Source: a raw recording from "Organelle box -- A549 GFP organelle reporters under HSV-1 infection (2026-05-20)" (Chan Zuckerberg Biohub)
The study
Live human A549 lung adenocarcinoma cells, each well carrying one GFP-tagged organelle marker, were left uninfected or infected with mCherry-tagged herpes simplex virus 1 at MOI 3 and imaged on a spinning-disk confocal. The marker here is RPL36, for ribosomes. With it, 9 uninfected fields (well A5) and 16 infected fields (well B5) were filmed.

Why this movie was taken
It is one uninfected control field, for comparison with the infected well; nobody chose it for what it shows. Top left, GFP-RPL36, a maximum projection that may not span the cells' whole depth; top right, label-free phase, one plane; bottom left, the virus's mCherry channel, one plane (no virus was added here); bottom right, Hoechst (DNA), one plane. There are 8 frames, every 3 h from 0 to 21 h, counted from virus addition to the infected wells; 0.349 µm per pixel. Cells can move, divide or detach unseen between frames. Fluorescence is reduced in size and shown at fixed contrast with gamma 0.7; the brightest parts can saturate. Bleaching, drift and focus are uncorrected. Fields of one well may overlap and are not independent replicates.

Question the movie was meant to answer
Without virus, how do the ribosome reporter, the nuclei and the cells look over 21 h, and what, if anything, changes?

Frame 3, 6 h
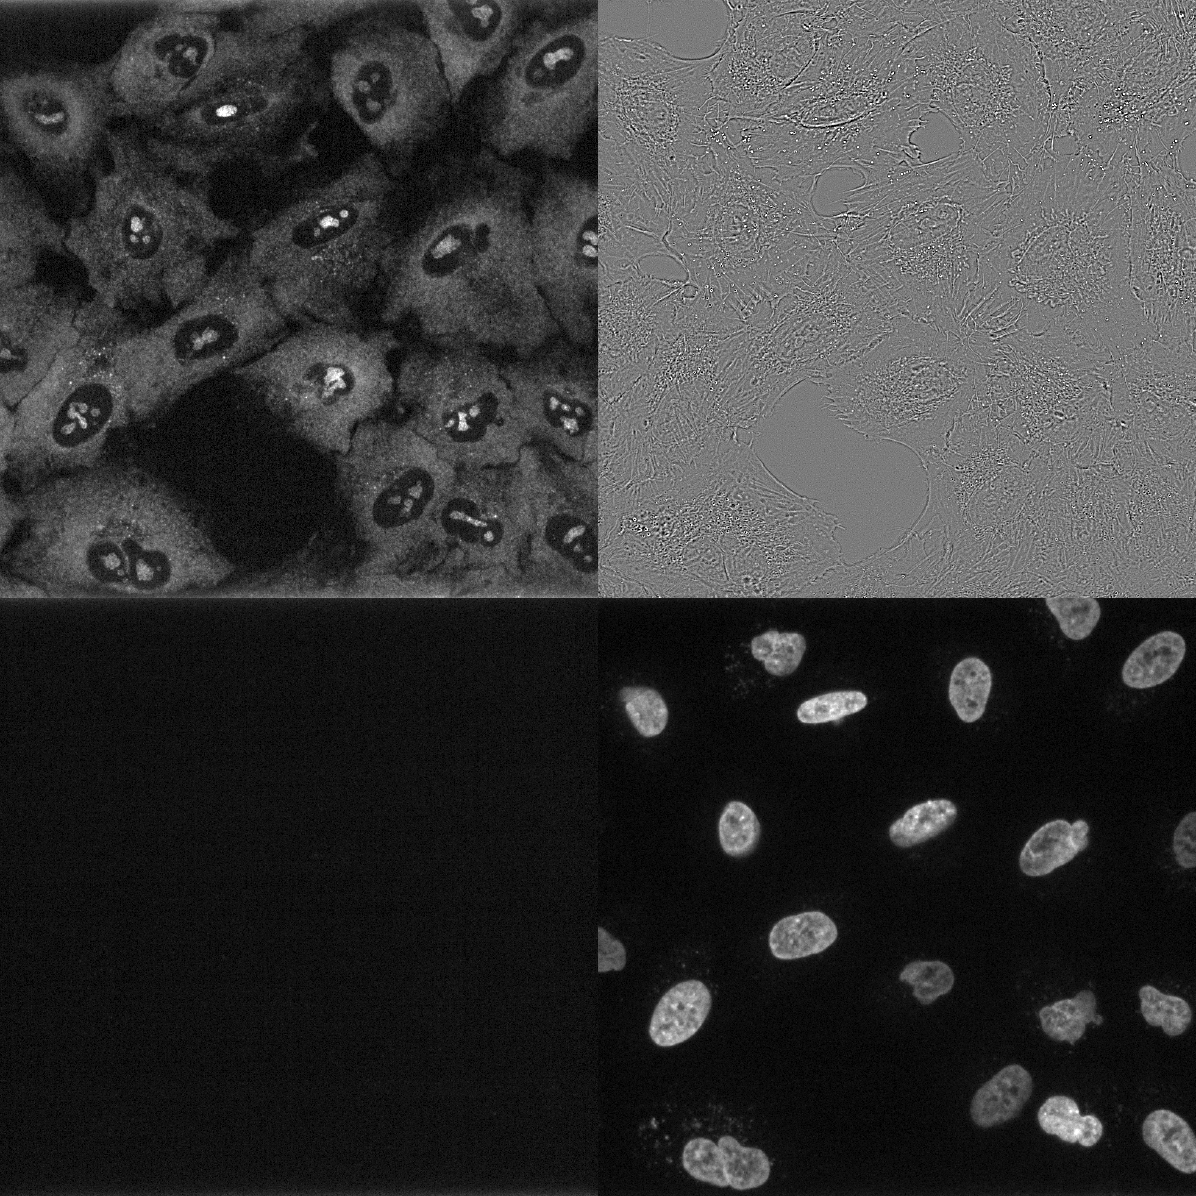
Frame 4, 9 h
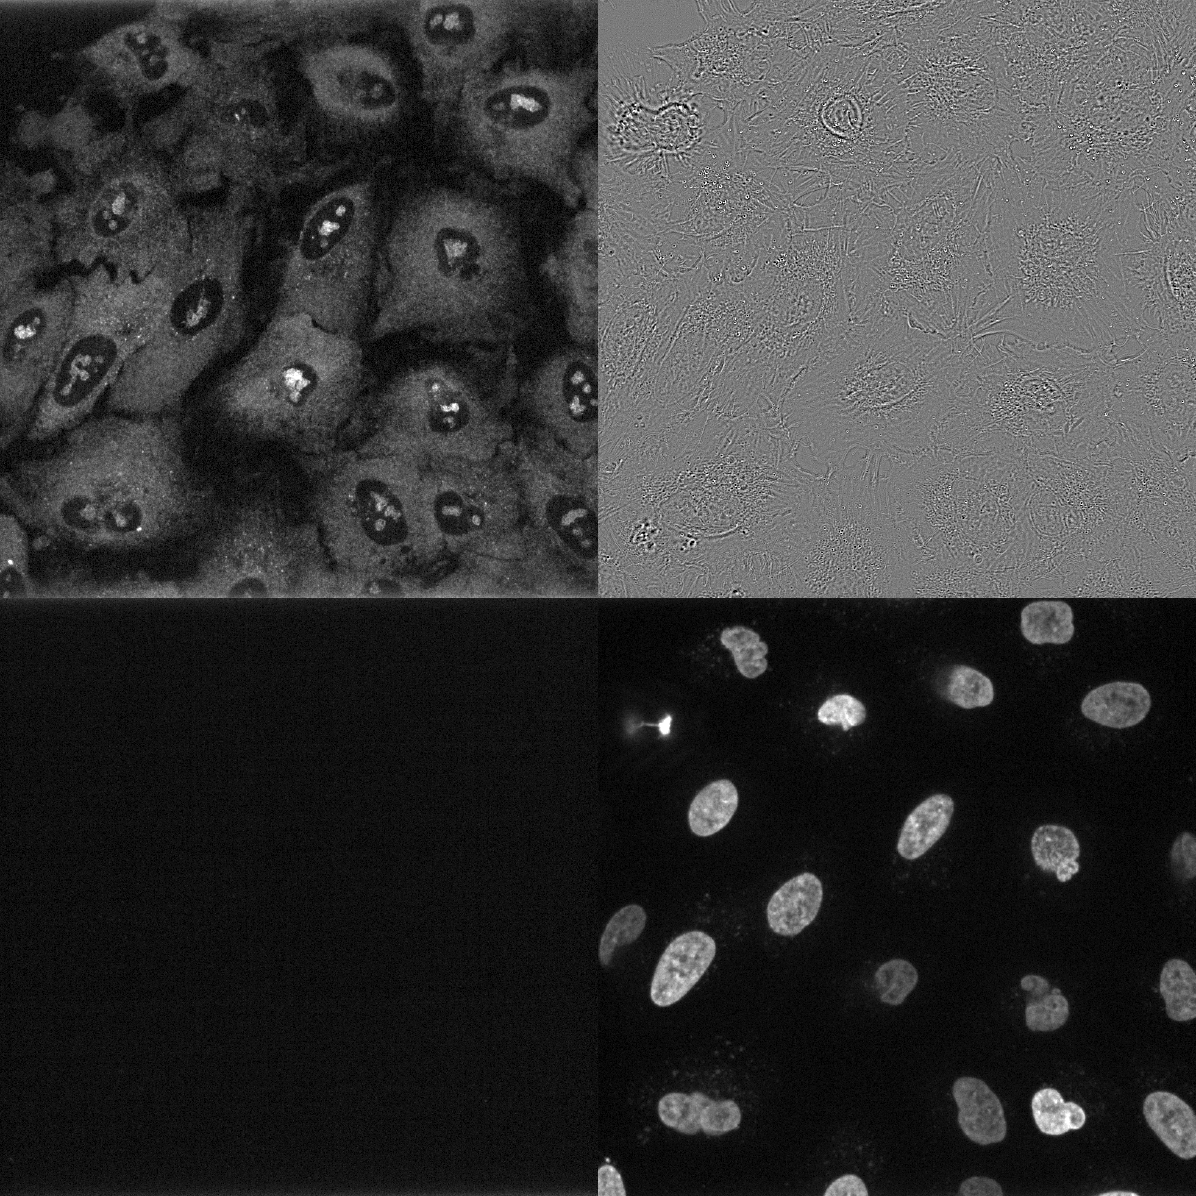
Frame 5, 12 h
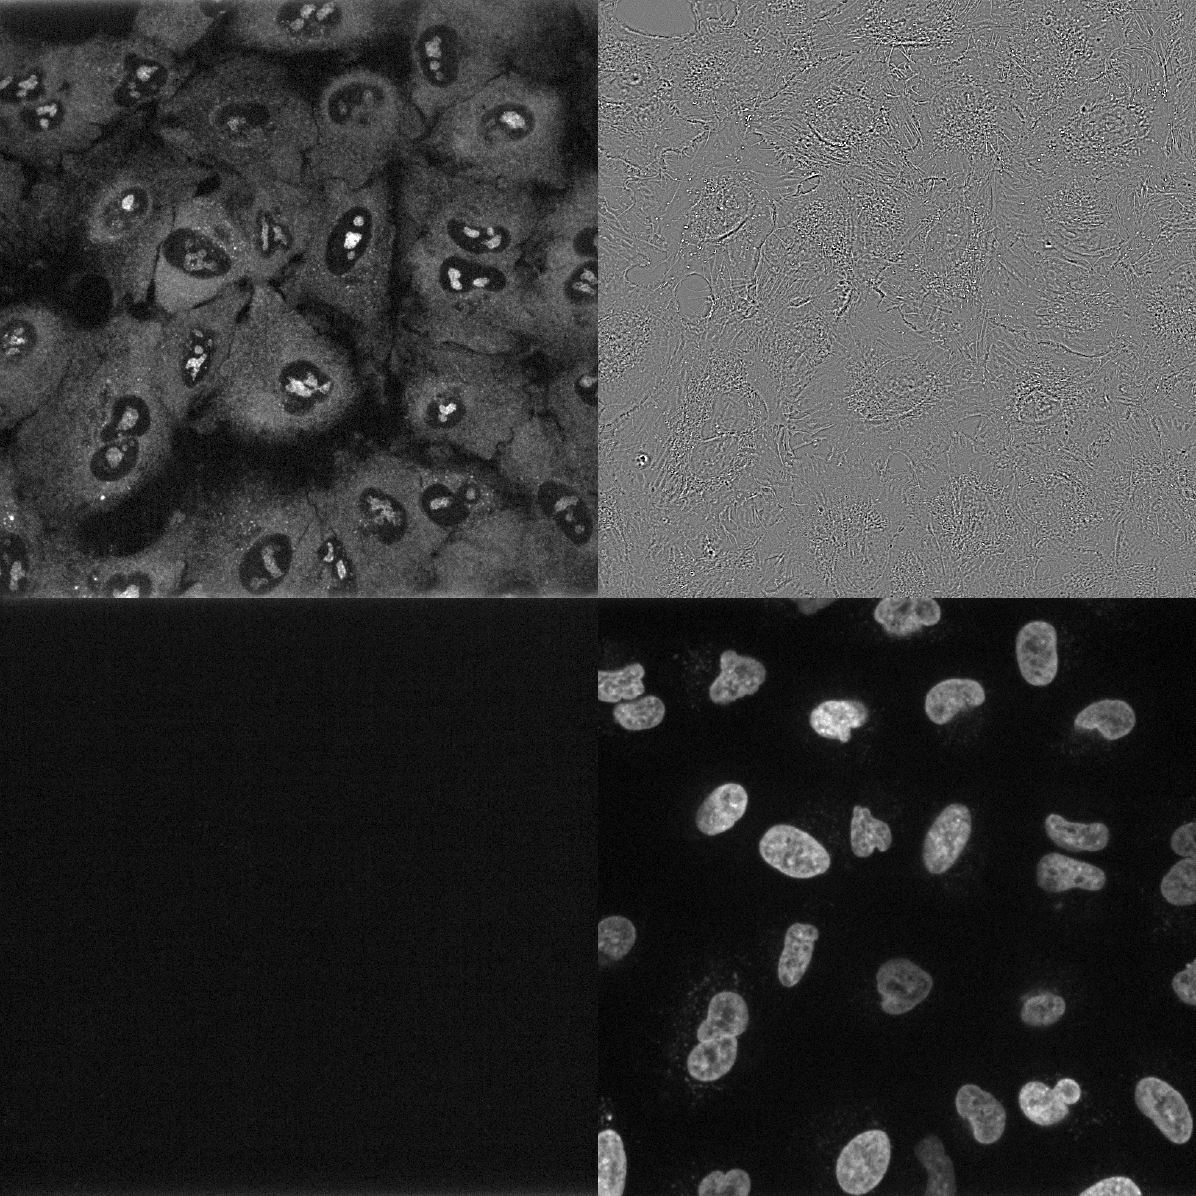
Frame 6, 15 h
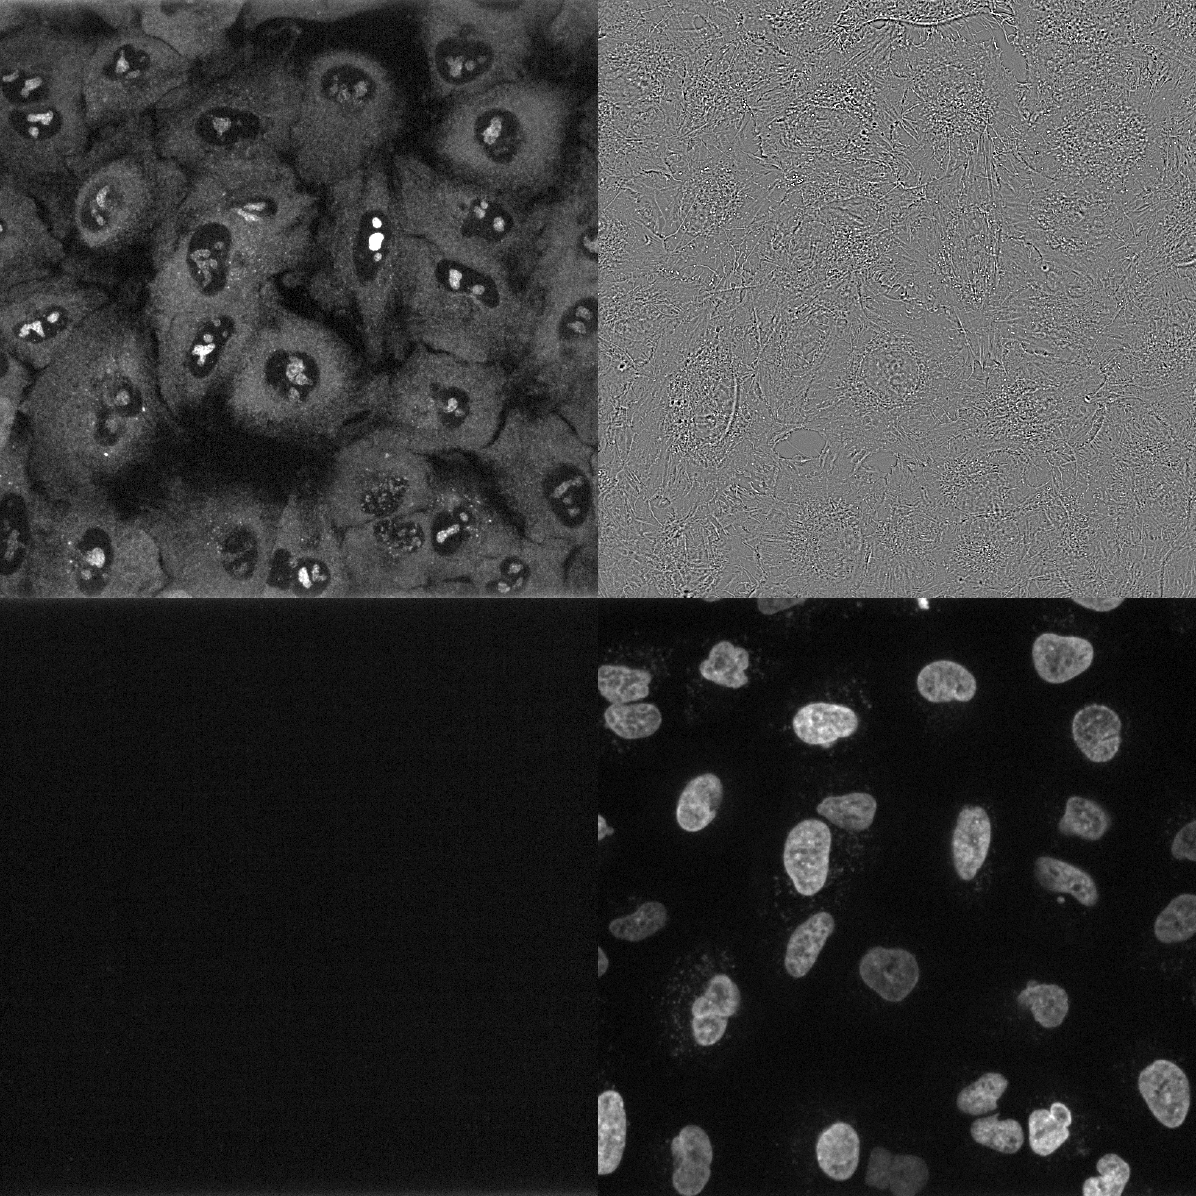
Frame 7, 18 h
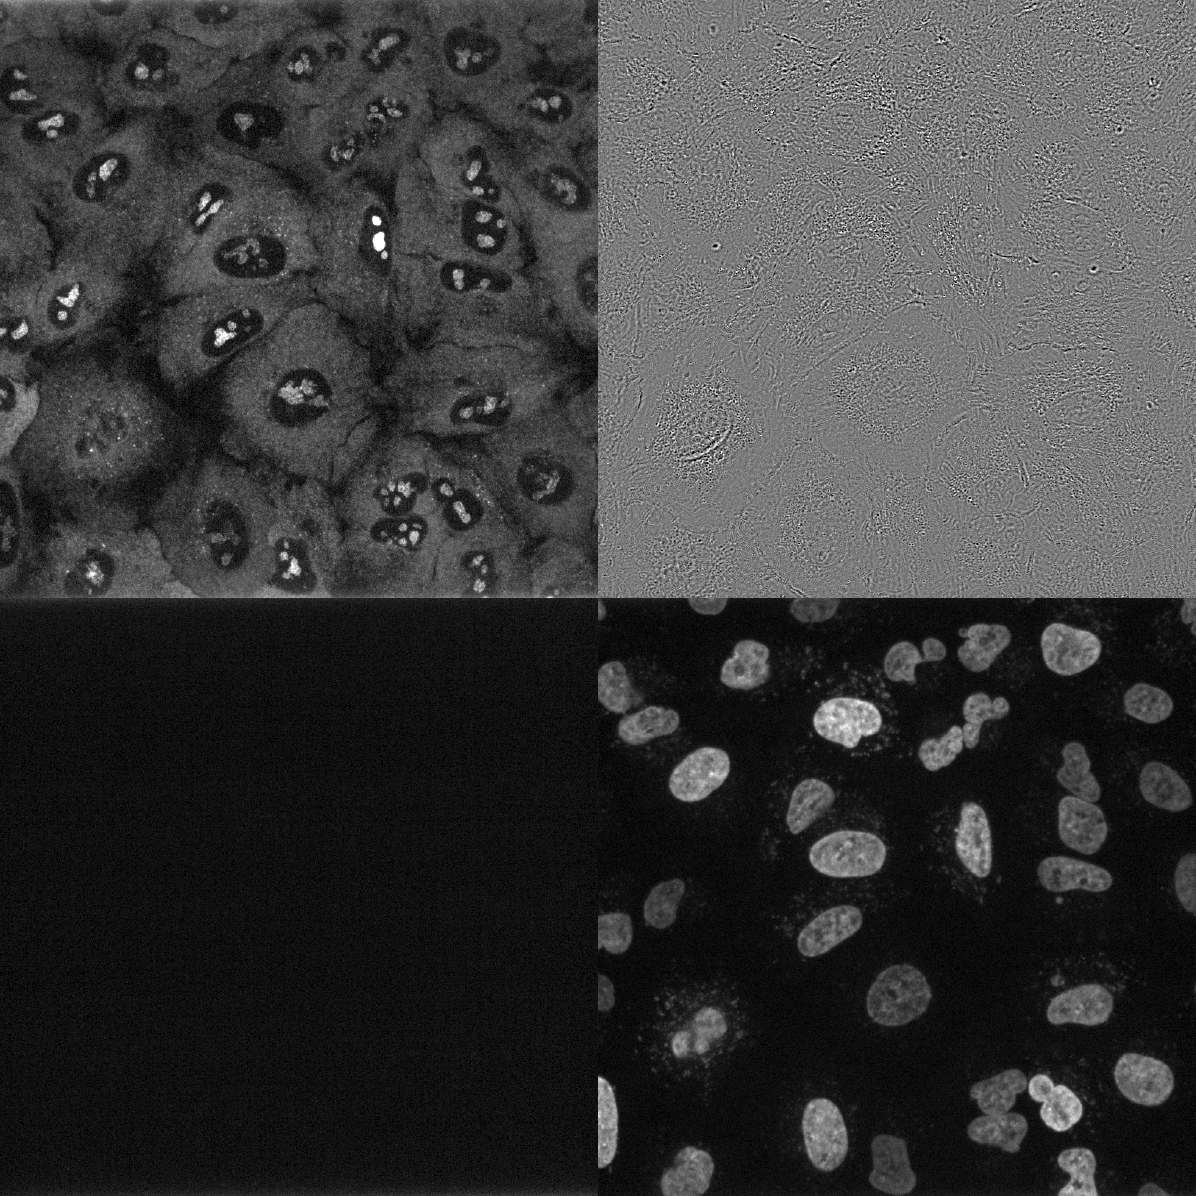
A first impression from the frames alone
One uninfected interphase cell loses most nucleolar RPL36 within 3 h, does not recover, and its nucleus then enlarges while staying Hoechst-bright. Seen: nucleolar GFP-RPL36 falls to about a tenth between 6 and 9 h and regains only about a quarter by 21 h. The nucleus condenses, then doubles in area, remains among the brightest in Hoechst and gains surrounding Hoechst puncta. Neighbours keep their nucleoli, so bleaching alone does not explain it. Known: blocking RNA polymerase I disrupts nucleolar ribosome assembly, and DNA-binding dyes plus light can damage DNA. Inference: (a) nucleolar stress in a cell with a heavy dye load; (b) an unseen mitosis that ended without division (slippage), leaving one restitution nucleus with more DNA and poorly rebuilt nucleoli; or (c) a mistaken identity or height change at 9 h. The compact, notched nucleus in a thick body at 9 h suits (b), but newborn daughters elsewhere rebuilt their nucleoli within hours, so (b) does not readily explain the lasting loss.

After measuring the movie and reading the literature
One cell's over-bright nucleolus dims and stays dim
In one uninfected cell an unusually bright ribosome-protein spot in the nucleus dimmed at some point between 6 and 15 h and stayed at a low-normal level to 21 h, with landmarks arguing that it did not divide; the cause is unknown and no second clear case was found.

One cell in one field shows this event. Among 361 matched links in four uninfected fields I found no clear second case, so nothing here extends beyond that cell.

The decisive test, the full GFP stack, cannot be run. The partial test I could run weakens the claim of loss within 3 h: the nucleus is among the softest of its field at 9 and 12 h, with edge-sharpness ranks of 0.12 and 0.10, and ordinary again at 15 and 18 h. A maximum projection that does not span the rounded cell could deepen the fall at those two times. I therefore compare 6 h with 15-21 h.

Over that span the change holds. The nucleolar peak drops from 245, partly saturated, to 80-99, and the integrated signal is about 40% at 15-18 h and about half at 21 h. A bump on the nuclear edge and the off-centre nucleolus persist, which argues against a swapped cell or a failed mitosis. Bleaching is not enough: other bright nucleoli keep a median of 92-93% of their peak per step.

The first reader's frame needs turning round. The exceptional state is the earlier one, the highest nucleolus-to-cytoplasm contrast of 713 nucleus-frames. The later nucleolus has ordinary contrast and a low-normal peak. The nucleus does double from its 9 h minimum, an off-focus frame, but is only 1.4 times its starting area. One plane cannot show DNA gain, and the cytoplasmic Hoechst puncta rise throughout the field.

I first thought that rounding reset an overloaded nucleolus. The counts do not support this as a rule. None of 22 other links with high contrast, and one of 36 with a high peak, fell below 0.55. Phase-ring strength does not correlate with nucleolar change in 360 other links, and in this cell an arc was present at 6 h before any fall. What remains is a coincidence in time, with the strongest ring of all links at 9 h. Contraction, lower ribosomal RNA synthesis and dye or light stress are all untested.

No paper accompanies the record. The closest work I opened shows that tagged ribosomal proteins shuttle rapidly and that surplus copies are degraded in the nucleus (PMC1885954). A change on this time scale is thus ordinary in kind; only the single untreated case is added. The raw stacks from 6 to 15 h would settle the height question.

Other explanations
1. Height, focus or projection range as the whole cause: about 0.15. It very likely affects 9 and 12 h (sharpness rank 0.12 and 0.10), and a cell in A_5_8 faded and recovered this way. It poorly explains 15-21 h. The GFP stack range cannot be checked from the projection, so it is not excluded.
2. Nucleolar stress or lower rRNA synthesis, with or without Hoechst plus light: about 0.25, may overlap with the best explanation. The nucleus is Hoechst-bright throughout, but other Hoechst-bright nuclei kept nucleoli; no marker, dose series or no-dye control.
3. Rounding or squeezing discharged the nucleolus: about 0.25, with the general tests above against it.
4. Mitotic slippage: about 0.04. The bump and the nucleolar position persist; no multilobed product; area and Hoechst do not show doubled DNA, and one plane could not.
5. Different cell at 9 h: about 0.03; landmarks and small movement argue against it.
6. Bleaching: not a sufficient cause. The field median goes only 32k to 28k over 6-9 h and other bright nucleoli hold a median ratio of 0.92-0.93.
7. Debris or a dead cell overhead as the source of the ring: not excluded (a dying cell lies to the left at 9 h).

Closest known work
Nearest opened: PMC1885954 (passages read), Lam 2007, time-lapse of HeLa cells with tagged ribosomal proteins. Same: nucleolar level is a fast balance of import, shuttling, assembly and nuclear degradation; proteasome inhibition raises nuclear RPL27-GFP about 80% in 4 h. Differs: drug-treated or bleached cells. Left as new: only a single untreated A549 cell whose very bright nucleolus falls lastingly, cause unknown.
PMC11468280 (passages read): Hoechst 33342 can inhibit proliferation at 57 nM. Differs: no nucleolar measure, and the dose here is unknown.
Search openings only, not opened: PMC10513380 (rRNA transcription maintains nucleolar structure), PMC5133708 (nucleolar oxidation in stress), PMC13743745 (nucleolar reorganisation on stress), PMC5962532 (SiR-Hoechst and DNA damage).
No print report of this exact single-cell event was found; the search covers titles and abstracts and would easily miss it.

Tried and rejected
Mistaken identity and slippage by landmarks: not supported; the automatic notch locator failed and is not relied on. Bleaching: not sufficient. Puncta as a mark of this cell: ordinary. DNA gain: cannot be tested from one plane. Bright nucleoli resetting as a rule: 0 of 22 and 1 of 36 links, rejected. Rounding linked to nucleolar loss across cells: no correlation in 360 links, though the ring score also picks up other sharp edges. Focus: fails at 9 and 12 h, acceptable at 15-18 h. Cannot be run here: full GFP z-stack, rRNA synthesis, stress markers, finer time steps, no-Hoechst control.

